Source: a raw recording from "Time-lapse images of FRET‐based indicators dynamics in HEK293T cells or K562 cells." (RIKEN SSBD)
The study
The project images FRET-based indicators of clustered protocadherins, cell-surface adhesion proteins involved in neuronal self-recognition. The collection compares original with optimized linkers, and matched with mismatched protocadherin pairs, by acceptor photobleaching at cell-cell contacts.

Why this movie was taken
It is one of several recordings of the matched γB2 pair with original (pre-optimization) linkers. Two separately transfected populations of live HEK293T cells were mixed and imaged 24 h later on an Olympus FV1000 confocal (60x, one plane). One population expresses mouse γB2 with the donor mTurquoise2 in EC1, the other γB2 with the acceptor Venus in EC5; both lack the intracellular domain. Top panel, cyan: donor, 405 nm excitation. Bottom, yellow: acceptor excited directly at 515 nm, not a FRET channel. Both show the same 27.6 x 7.2 µm field at 0.046 µm per pixel (raw 0.138, smoothed, enlarged 3x). 60 frames, about 1.05 s apart, 0 to 61.9 s. Between frames 10 (9.4 s) and 11 (10.5 s), a full-power 515 nm pulse was aimed at an undrawn 2.8 µm circle, about 90% from left and 42% from top of each panel. Contrast is fixed per channel, without drift or fading correction; the brightest donor pixels saturate.

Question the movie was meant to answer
How, if at all, do donor and acceptor signals at the targeted spot and along the rest of the contact differ before and after the pulse?

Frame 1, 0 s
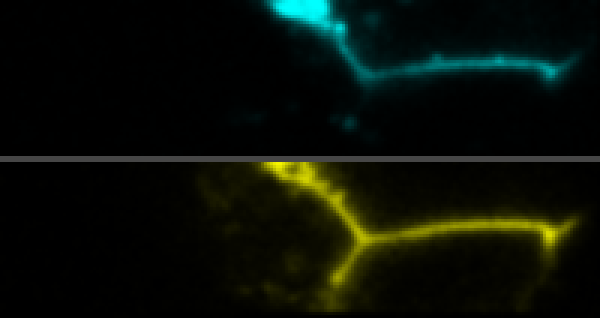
HEK293T cells displaying the two halves of a γB2 FRET pair meet along a shared contact. In other work, clustered protocadherins recognise identical partners through antiparallel EC1–EC4 binding between cells, while membrane-proximal domains pair in cis, together building zipper-like arrays [PMC8901172]; the γB2 ectodomain shows both interactions in solution [PMC5106212]. That antiparallel arrangement should bring mTurquoise2 in EC1 of one cell near Venus in EC5 of the other, so the donor can lose energy to the acceptor. Without the intracellular domain, the recognition ectodomains remain. Bleaching Venus locally tests this: if the pair is close enough, the donor should brighten there, while the unbleached contact serves as a comparison.

Before the pulse, donor and acceptor share a continuous, gently arched line, consistent with matched γB2 enriched at the junction, although co-localisation at this resolution cannot prove binding or FRET. Faint donor haze and small donor puncta above the arch mark the donor cell. Venus lines all three arms of a Y-shaped junction, and its lower arm lacks a donor line, so the donor cell probably touches two Venus cells that also touch each other. Both proteins are concentrated at the far corner, within or beside the target, perhaps from clustering or folded membrane. The saturated donor mass at the opposite end, probably overlapping membrane or an intracellular pool, cannot reveal modest brightening.

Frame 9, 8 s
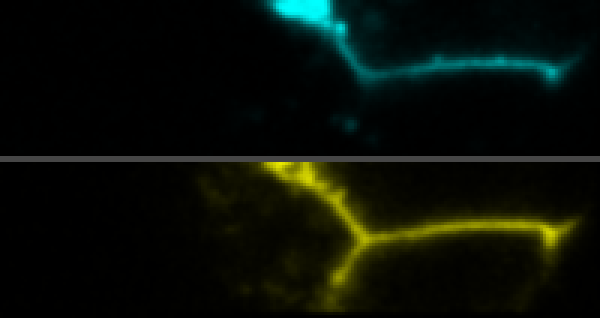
The junction stays in a steady state through these last seconds before the pulse. Donor and Venus γB2 keep the same arched line, and the small donor puncta on its upper side hold their places. The adhesion therefore looks stable on this timescale, as expected if γB2 is held in trans-bound arrays, although exchange of molecules within a steady line would be invisible here.

Venus γB2 has dimmed by about 2–3% since the start, at the far corner and along the rest of the contact alike, with no matching donor rise. Because the loss is shared by the whole junction, mild bleaching by repeated scanning explains it better than any local change in adhesion.

Venus also faintly fills the interior of the cell on the outer side of the Y, which supports reading that cell as a second acceptor cell and the lower arm as a Venus–Venus contact.

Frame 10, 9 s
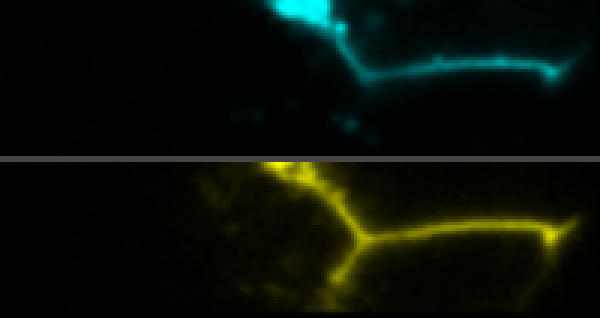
The junction is still at steady state in this last frame before the pulse, so it gives the baseline for the test. Donor and Venus γB2 keep the same arched line and three-way vertex, with no sign that the cells are sliding or peeling apart. Donor brightness along the arch and corner has varied by only about 1–2% between frames. Venus has faded by about 4–5% over the nine seconds, and equally far from the target, as expected from repeated scanning. A real response to the pulse must exceed both.

The lower arm still carries Venus without a donor line, supporting a Venus–Venus contact there. A small donor-channel spot persists beside that arm, apparently inside the cell under the arch, with fainter ones in both lower cells. They may be donor protein taken up from the neighbour or autofluorescence excited at 405 nm; this movie cannot distinguish them.

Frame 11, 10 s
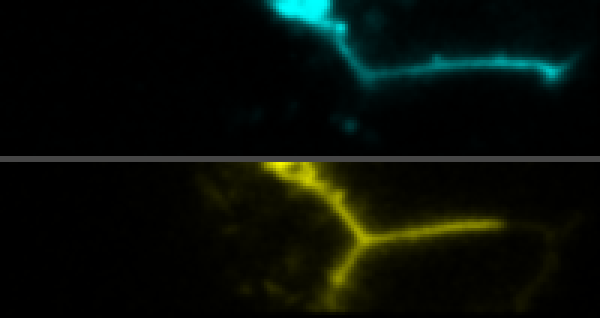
The pulse has destroyed most of the Venus fluorescence at the far corner, removing the acceptor from γB2 pairs there without dismantling the contact. Venus falls to about a seventh along the last stretch of the arch, the bright corner and the short arm beyond it, far exceeding the earlier variation. The donor still outlines this stretch in the same place, so γB2 has been darkened rather than lost.

Donor γB2 in the bleached segment and corner is about 15% brighter relative to the middle of the arch, roughly ten times its frame-to-frame scatter, while the rest of the arch gains no more than about 3%. That is the local dequenching expected if mTurquoise2 had been passing energy to Venus across matched γB2 complexes. Because the gain follows the bleached stretch and the contact has not shifted, a focus change is unlikely. A Venus photoproduct is not excluded, nor is direct activation of the donor by the pulse: yellow-excitation light raised CFP and Cerulean by about 10–15% without any acceptor in other work [PMC3072413].

Venus falls away within about a micrometre at the bleach edge, so little bright γB2 has mixed in within about a second, consistent with slow movement in bound arrays.

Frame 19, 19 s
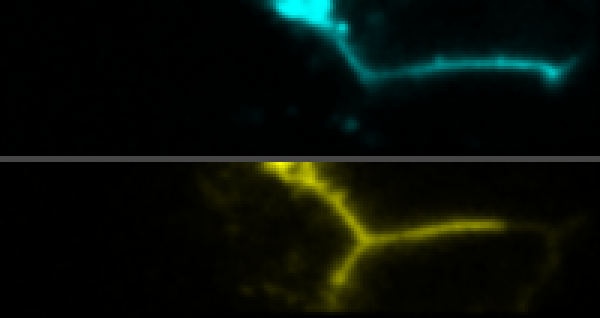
The matched γB2 contact is holding most of its molecules in place: nine seconds after the pulse, Venus in the bleached stretch is still a faint trace and its boundary with the bright arch is about as abrupt as before. Freely diffusing membrane proteins would have blurred that edge, so this strengthens the idea of slow exchange, as expected for γB2 held in trans and cis arrays. A small part does return: corrected for overall fading, Venus at the corner rises from about 14% to 18% of its starting level within roughly four seconds and then levels off. That may be a minor mobile γB2 pool, or Venus recovering from a reversible dark state.

Donor γB2 in the bleached stretch and corner has stayed about 15% brighter than before the pulse, relative to the unbleached middle of the arch, in every frame since. The rise is therefore a lasting step rather than flicker, as lost energy transfer with Venus still dark would give, although a Venus photoproduct or light-activated donor could also persist. The unchanged Y-shaped junction argues against peeling or cell movement as the cause.

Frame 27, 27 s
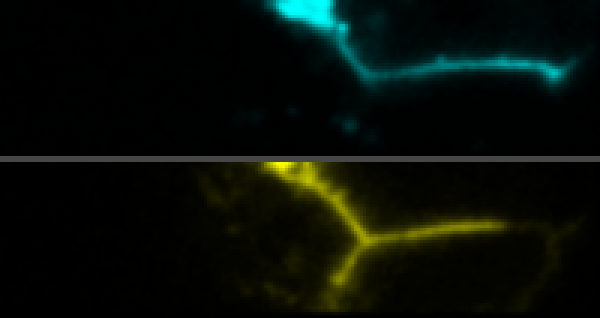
The matched γB2 contact stays in its post-bleach state, with no distinct event over these eight seconds. About 17 s after the pulse, Venus in the bleached stretch and corner is still a faint trace, and its edge with the bright arch has neither moved nor visibly softened. Membrane proteins diffusing freely at a typical 0.1 µm²/s would spread nearly 2 µm in that time. The lasting edge therefore points to γB2 that is largely immobile here, probably because trans and cis binding links it into arrays, although crowding could also slow it.

Donor γB2 still outlines the bleached stretch and corner, confirming that the adhesion itself survives. The corner was already the brightest part of this contact before the pulse, so its brightness alone says nothing; but against its own earlier level, and relative to the unbleached middle of the arch, the bleached stretch holds a gain of about 15%. That lasting gain beside dark, immobile Venus is what dequenching across matched pairs predicts.

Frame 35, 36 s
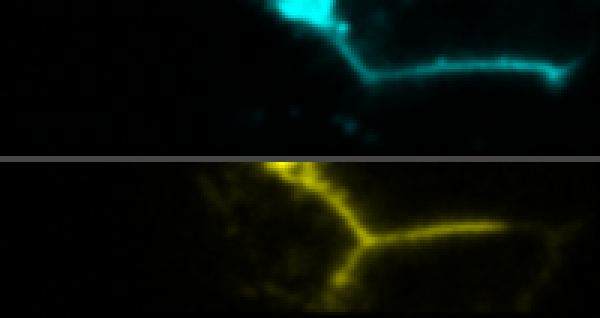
The matched γB2 contact again shows no distinct event, and that persistence is the result. About 26 s after the pulse, Venus γB2 still ends sharply where the bright arch meets the bleached stretch. If that edge has blurred by less than about half a micrometre, Venus γB2 diffuses there at no more than roughly 0.005 µm²/s, so most of it is probably held in trans and cis arrays.

The bleach tests only the Venus cell's molecules. The donor puncta along the upper side of the arch have shifted by less than about 0.2 µm, partly with the contact itself, hinting that the partner cell's γB2 clusters are anchored too. If both partners stay put, the same donors keep facing darkened acceptors, so any dequenching should last.

It does last: donor γB2 in the bleached stretch and corner is still about 15% above its level before the pulse, relative to the unbleached middle of the arch, with no decline since 27 s. Neither flicker nor donor bleaching by the 405 nm scans has eroded it, which favours the FRET interpretation without excluding a stable photoproduct or light-activated donor.

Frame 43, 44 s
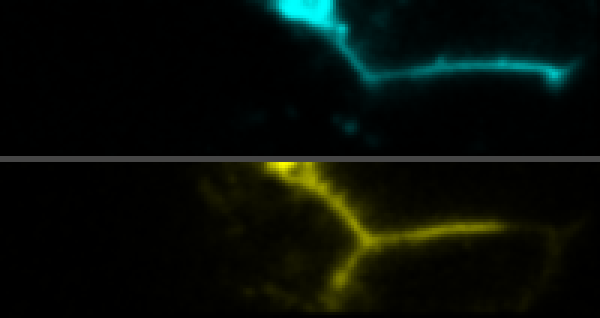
The matched γB2 contact shows no distinct event over these eight seconds. About 34 s after the pulse, Venus γB2 still ends at the same place on the arch, but the edge is becoming slightly softer, its blur having grown from about 0.5 to 0.6 µm since the pulse. That corresponds to only about 0.002 µm²/s, so exchange along the contact is very slow rather than absent.

The bleached stretch also stays dark along its length, so the cell is probably not adding much bright γB2 from internal vesicles, a route that could refill the middle without blurring the edge. The corner is a weaker test of lateral movement: the Venus membrane descending from it is faint even beyond the expected target, so little bright protein is available from that side. The case for γB2 held in arrays therefore rests mainly on the arch edge.

Donor γB2 still outlines the bleached segment and corner, about 15% above its level before the pulse relative to the middle of the arch, with its upper puncta nearly in place. The gain is holding without decay, as lasting dequenching predicts.

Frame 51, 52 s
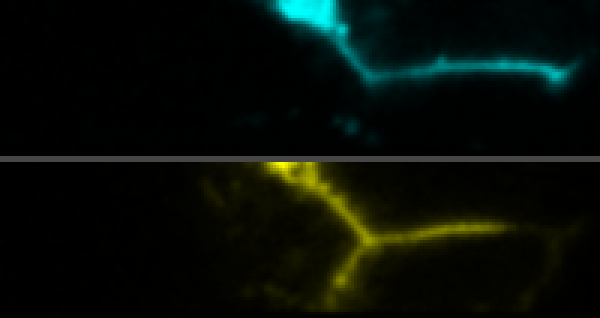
The matched γB2 contact still shows no distinct event. About 42 s after the pulse, Venus γB2 remains depleted along the bleached stretch. Its edge with the bright arch has moved by no more than it wavers between frames, a few hundredths of a micrometre. The whole contact, donor and Venus together, has meanwhile crept about 0.1 µm toward the cell under the arch, so the cells shift slightly as a unit without coming apart. None of this looks like bright γB2 flooding inward, and it does not weaken the case for slow exchange in bound arrays.

Donor γB2 keeps its bright segment, corner and upper puncta. In the bleached part it is still about 15% above its level before the pulse relative to the middle of the arch, so the gain has lasted more than 40 s, as expected while the acceptors stay dark.

The faint donor-channel spots in the cells below also stay nearly still. Small endocytic vesicles often move over such times, so these may be tethered endosomes or lysosomes, or simply autofluorescent bodies.

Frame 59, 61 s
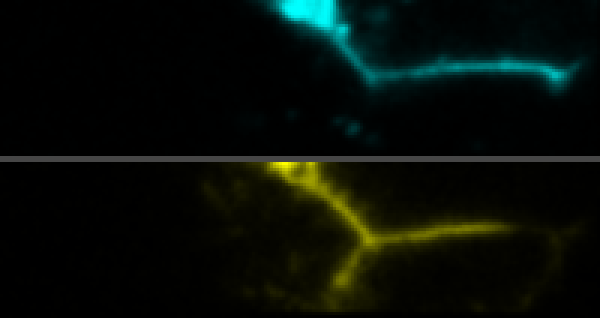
The matched γB2 contact ends the recording intact and with almost no visible exchange. About 51 s after the pulse, Venus γB2 is still depleted in the bleached stretch. Its edge with the bright arch keeps its place, and its blur has widened only from about 0.5 to 0.6–0.7 µm since the pulse, a spread of roughly 0.002 µm²/s. The unbleached arch and the Venus-only lower arm have each lost about 15–17% since the start. They have faded gradually together since before the pulse, so scanning bleach is likelier than γB2 draining into the dark segment. Trans and cis arrays remain a good explanation for this near-immobility, but without a non-binding control, crowding or tethering cannot be excluded.

Donor γB2 still outlines the bleached segment and corner, about 15% brighter than before the pulse relative to the middle of the arch. The rise came in one step with the loss of Venus, stayed local and has not decayed. This supports modest energy transfer between matched partners through these original linkers, provided that the pulse did not itself brighten the donor or make a donor-like Venus product.

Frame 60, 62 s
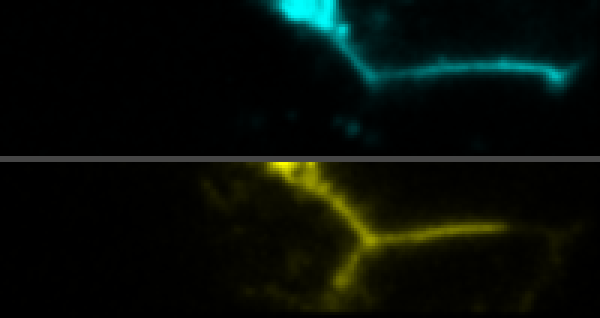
The matched γB2 contact shows no new event in this last second. Venus γB2 remains depleted along the bleached stretch and corner, and its edge with the bright arch has not moved since 61 s beyond its usual wavering. Lateral exchange therefore stays slow through about 52 s after the pulse.

Donor γB2 still outlines the whole contact, with its corner and the faint spots in the cells below in place, so the adhesion has outlasted the loss of acceptor fluorescence. The donor gain in the bleached part, 15–20% relative to the middle of the arch, is still present in this final frame. If all of it is dequenching, the donors there were losing roughly 13–15% of their energy to Venus, and slightly more if the remaining Venus still accepts some. A modest value need not mean weak adhesion: original linkers may hold the fluorophores too far apart or poorly oriented, or many donors may lack a Venus partner. This movie cannot separate those possibilities.

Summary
Matched γB2 joins HEK293T cells along a shared contact: one cell carries mTurquoise2 in EC1, its neighbours probably Venus in EC5. Known antiparallel trans binding could bring these fluorophores close enough for energy transfer. From 0 to 9.4 s donor and Venus share a steady arch and concentrate at its far corner. At 10.5 s the pulse has cut Venus to about a seventh along the last stretch of arch and the corner, while donor still outlines both, so the adhesion survives. Donor there steps up by about 15% and stays up, consistent with mTurquoise2 losing an energy acceptor. Venus at the corner regains only about 4% of its starting level, within a few seconds, then stops. Its bleach edge stays put and softens only slightly (roughly 0.002 µm²/s) while the whole junction creeps about 0.1 µm. Most Venus γB2 therefore exchanges very slowly, probably because trans and cis binding links it into arrays, though crowding or tethering could also slow it. Unbleached Venus fades steadily by about 15–17% from the first frame on, probably from scanning.

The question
Largely answered for what changed, less so for why. At the target, Venus falls to about 14% and stays below about 20% to the end, while the rest of the contact only fades slowly. Donor in the bleached stretch and corner rises about 15% at 10.5 s relative to the middle of the arch, about ten times its scatter before the pulse, and remains 15–18% up on average through 62 s. The unbleached arch changes by no more than about 3% at the pulse. Its part nearest the three-way vertex then brightens gradually, by about 10% by the end, as the junction shifts. If all the local step is dequenching, the apparent transfer efficiency is about 13%. Two other recordings with these linkers show initial steps of about 11–15%, and one with optimized linkers about 37%, which fits a linker-dependent transfer. However, light of the bleaching wavelength can raise cyan proteins by 10–15% without any acceptor (shown for CFP and Cerulean, PMC3072413), so donor-only and mismatched controls are needed before the whole step is called FRET.

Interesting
1. Venus γB2 stays almost immobile although it lacks the intracellular domain. Ectodomain binding alone may hold it, without cytoplasmic anchoring; the related γB4 without its intracellular domain forms ordered zigzag arrays between cells (PMC11830823). The slow exchange is clear here; its cause is not. Compare recovery in free membrane, in mismatched pairs and in cis- or trans-binding mutants.

2. Donor appears as faint spots inside the cells below the arch. They could be γB2 pulled from the neighbour and internalised, or autofluorescence; confidence in uptake is low. Image Venus-only cultures at 405 nm, then label endosomes and block endocytosis in mixed cultures.

3. Venus lines a third junction arm that lacks a donor line, probably where two Venus cells meet. If so, γB2 accumulates between like-labelled cells too, and Venus at the vertex may be shared between donor-facing and Venus-facing contacts. I am fairly confident of the geometry, but not of the sharing. A z-stack with cell-specific cytoplasmic markers would identify the cells; bleaching the lower arm would test exchange around the vertex.

